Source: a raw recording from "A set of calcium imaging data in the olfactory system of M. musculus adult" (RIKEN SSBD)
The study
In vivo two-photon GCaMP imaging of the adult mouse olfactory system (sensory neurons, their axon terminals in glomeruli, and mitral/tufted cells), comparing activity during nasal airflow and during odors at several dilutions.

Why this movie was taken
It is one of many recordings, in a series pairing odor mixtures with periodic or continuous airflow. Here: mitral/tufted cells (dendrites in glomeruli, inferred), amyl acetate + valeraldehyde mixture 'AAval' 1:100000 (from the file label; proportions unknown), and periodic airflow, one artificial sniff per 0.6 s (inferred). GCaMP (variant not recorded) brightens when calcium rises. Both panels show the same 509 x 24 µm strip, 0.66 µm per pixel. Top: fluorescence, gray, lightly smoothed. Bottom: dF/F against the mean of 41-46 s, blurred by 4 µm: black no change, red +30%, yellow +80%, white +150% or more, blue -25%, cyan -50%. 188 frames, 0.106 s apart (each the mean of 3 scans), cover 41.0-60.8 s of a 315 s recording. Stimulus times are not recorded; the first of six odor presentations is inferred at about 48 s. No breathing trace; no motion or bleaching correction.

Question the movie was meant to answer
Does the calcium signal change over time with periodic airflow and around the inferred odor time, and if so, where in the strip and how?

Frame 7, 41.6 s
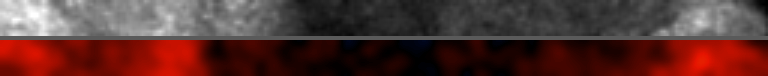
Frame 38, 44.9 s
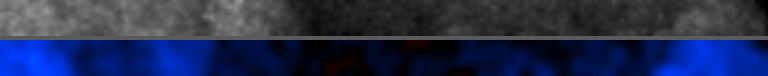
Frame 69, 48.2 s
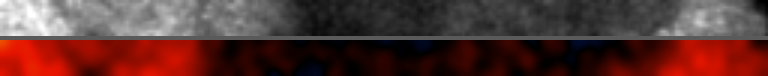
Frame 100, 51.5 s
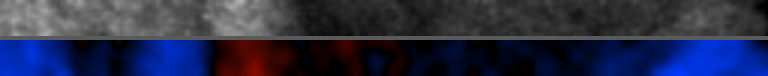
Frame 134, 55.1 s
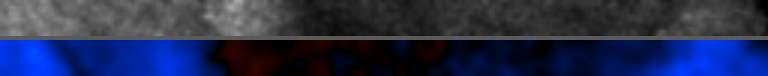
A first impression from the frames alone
A glomerulus between an excited and a suppressed neighbour keeps its ordinary sniff response through the odor. Seen: at 48.8 and 49.5 s the inner margin is raised roughly 20%, near its usual crest, while the adjoining third glomerulus is clearly below its mean across a sharp border and the neighbour on its other side is strongly excited. The outer glomerulus, which shares the margin's airflow timing to about 0.01 s, loses its crests. Inference: the margin acts as an internal control. The sniff still reached the nose and sensory drive persisted, so the suppression elsewhere is specific to certain glomeruli. Inhibition that simply spreads with distance from the excited glomeruli would be expected to hit the margin too. This favours receptor-specific antagonism or selectively wired inhibition.

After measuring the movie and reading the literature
Spared-looking glomerulus is probably not an untouched control
One small olfactory-bulb unit keeps bobbing with each sniff during an odor while two nearby units are damped, but in steady airflow the same site brightens with the odor, so its steadiness may be an odor response or stray light and not an undisturbed sniff signal.

Limits first. Everything rests on one field, one odor presentation per movie and two sniffs in each of two periodic movies. Light spread from the bright neighbour could not be excluded, and the cause of the suppression was not tested.

A narrow glomerulus lies between one that the odor excites and one that it suppresses. Its pixels fluctuate together, apart from both neighbours, in 4 of 4 movies. As recorded, its crests during odor stay within the range of non-odor crests in 4 of 4 sniffs, though the second in movie _8 is among the three lowest of 30. The outer and third glomeruli fall in 2 of 2 periodic movies, by about 0.2 and 0.24; the outer one keeps about 70% of its oscillation. The first reader's observation therefore holds.

The step to an internal control does not. With continuous airflow the same site brightens at odor time in 2 of 2 movies. If that rise is the glomerulus's own, it is odor-driven, and its normal crest may combine odor excitation with reduced airflow drive: 4 of 4 crests lie below the sum of the two. If the rise is stray light, the same leak must be taken off the periodic crests, and at 17.5% leakage 3 of 4 fall to the bottom of the normal range. Either way an untouched sniff response is not shown.

The spread tests disagree. For spread: the relative rise declines with distance in _5, the ratio to the neighbour is similar in both continuous movies, and the two covary at rest. Against it: there is little halo on the outer side, the profile is flat in _7, the second crest grows in the main movie while the neighbour halves, and the neighbour's tail is missing. The outer-side test is weakened because that unit may itself be suppressed. I lean to weak odor drive, at about 55%, with spread at 30%.

Scan averaging and slow sampling change single crest heights, but the comparison crests share them. They do not explain opposite signs in neighbours.

Selective suppression is in line with published work. The nearest paper opened finds mitral/tufted calcium suppression accompanied by reduced glutamate input; others report inhibition from scattered glomeruli and mixed signs in a field. What is left as new is this one arrangement, and a possible sub-additive response in one glomerulus. The probable source could not be read. The tests still needed are the other presentations, each component alone, a wider map and axon imaging of this glomerulus.

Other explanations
1. Light spread or out-of-focus signal makes the continuous-flow rise and hides lowered periodic crests, about 30%. For: decline with distance in 1 of 2 continuous movies (_5); margin/excited ratio similar in both (0.18, 0.17), quiet covariance r 0.37 and 0.52; margin second/first sniff ratio 0.63 and 0.71 loosely tracks the excited unit's 0.84 and 0.90. If spread is 17.5% of the excited signal, corrected crests are 0.049 and 0.148 (main), 0.061 and 0.057 (_8): 3 of 4 are at or near the bottom of all non-odor crests (0 of 30, 16 of 30, 1 of 29, 0 of 29 as low). That would meet the first reader's own refutation condition.
Against: little halo on the outer side at matched distance (0.013 in _5, -0.020 in _7 at 7 native px, against 0.20-0.24 on the margin side), although odor suppression of the outer unit could cancel it, notably in _7; dF/F flat in _7 (-0.006, 95% -0.043 to 0.030); in the main movie the margin's second crest is 1.3 times its first while the excited unit falls to 0.46; the excited tail (0.07-0.08) is absent from the margin (-0.007, 0.001; SD 0.007).

2. Unaffected bystander (first reader), about 10%. For: 4 of 4 crests in range; phase-matched excess near zero beyond the border in the main movie. Needs the continuous-flow rise to be spread, yet spread that large would lower the corrected periodic crests. Against: 2 of 2 continuous movies.

3. Motion, bleaching, display, under 5%.

Receptor antagonism versus wired inhibition for the suppressed units: untested here.

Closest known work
Nearest: PMC8059884 (passages opened). Inhalation-linked glutamate and calcium on mitral/tufted dendrites; suppressed calcium nearly always comes with suppressed glutamate. Same: odor suppression of M/T signals. Differs: no unit compared between opposite neighbours.

PMC6367436 (passages opened): lateral inhibition from few unorganized glomeruli; nearby cells can differ. Same: selectivity not set by distance. Differs: electrophysiology, light stimulation.

PMC11908152 (passages opened): excited and suppressed M/T glomeruli, awake mice. Differs: no airflow-evoked baseline.

PMC7335155 (passages opened): antagonism in OSNs for mixtures. Differs: input side.

PMC13116878 (passages opened): summarises Iwata 2017 on airflow responses (about 50% of glomeruli in OSN axons, 80% by mitral dendrites).

Iwata 2017 and Inagaki 2020: cited, not opened. Left as new: only this one field's arrangement, and a possible sub-additive odor-airflow response in one glomerulus.

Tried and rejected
Margin as mere edge of the excited unit: set aside (separate residual block in 4 of 4). Pure spread: tested five ways, mixed result, not rejected. My earlier statement that dF/F is flat across the margin holds for _7, main and _8 but not _5. In the periodic movies the phase-matched excess is near zero, so flatness there says little. Processing: each frame averages 3 scans and there are about 5.7 frames per sniff, so a crest height varies with sampling; this is in the null because non-odor crests are sampled the same way. Light smoothing and the colour panel's 4 um blur could mix borders, but the centre used is 11-12 um or more inside px 145. Clipping under 0.1% of values. Excerpting leaves one of six presentations. Checks used 0.1064 s per frame; a check used 0.10588. A check failed on syntax.

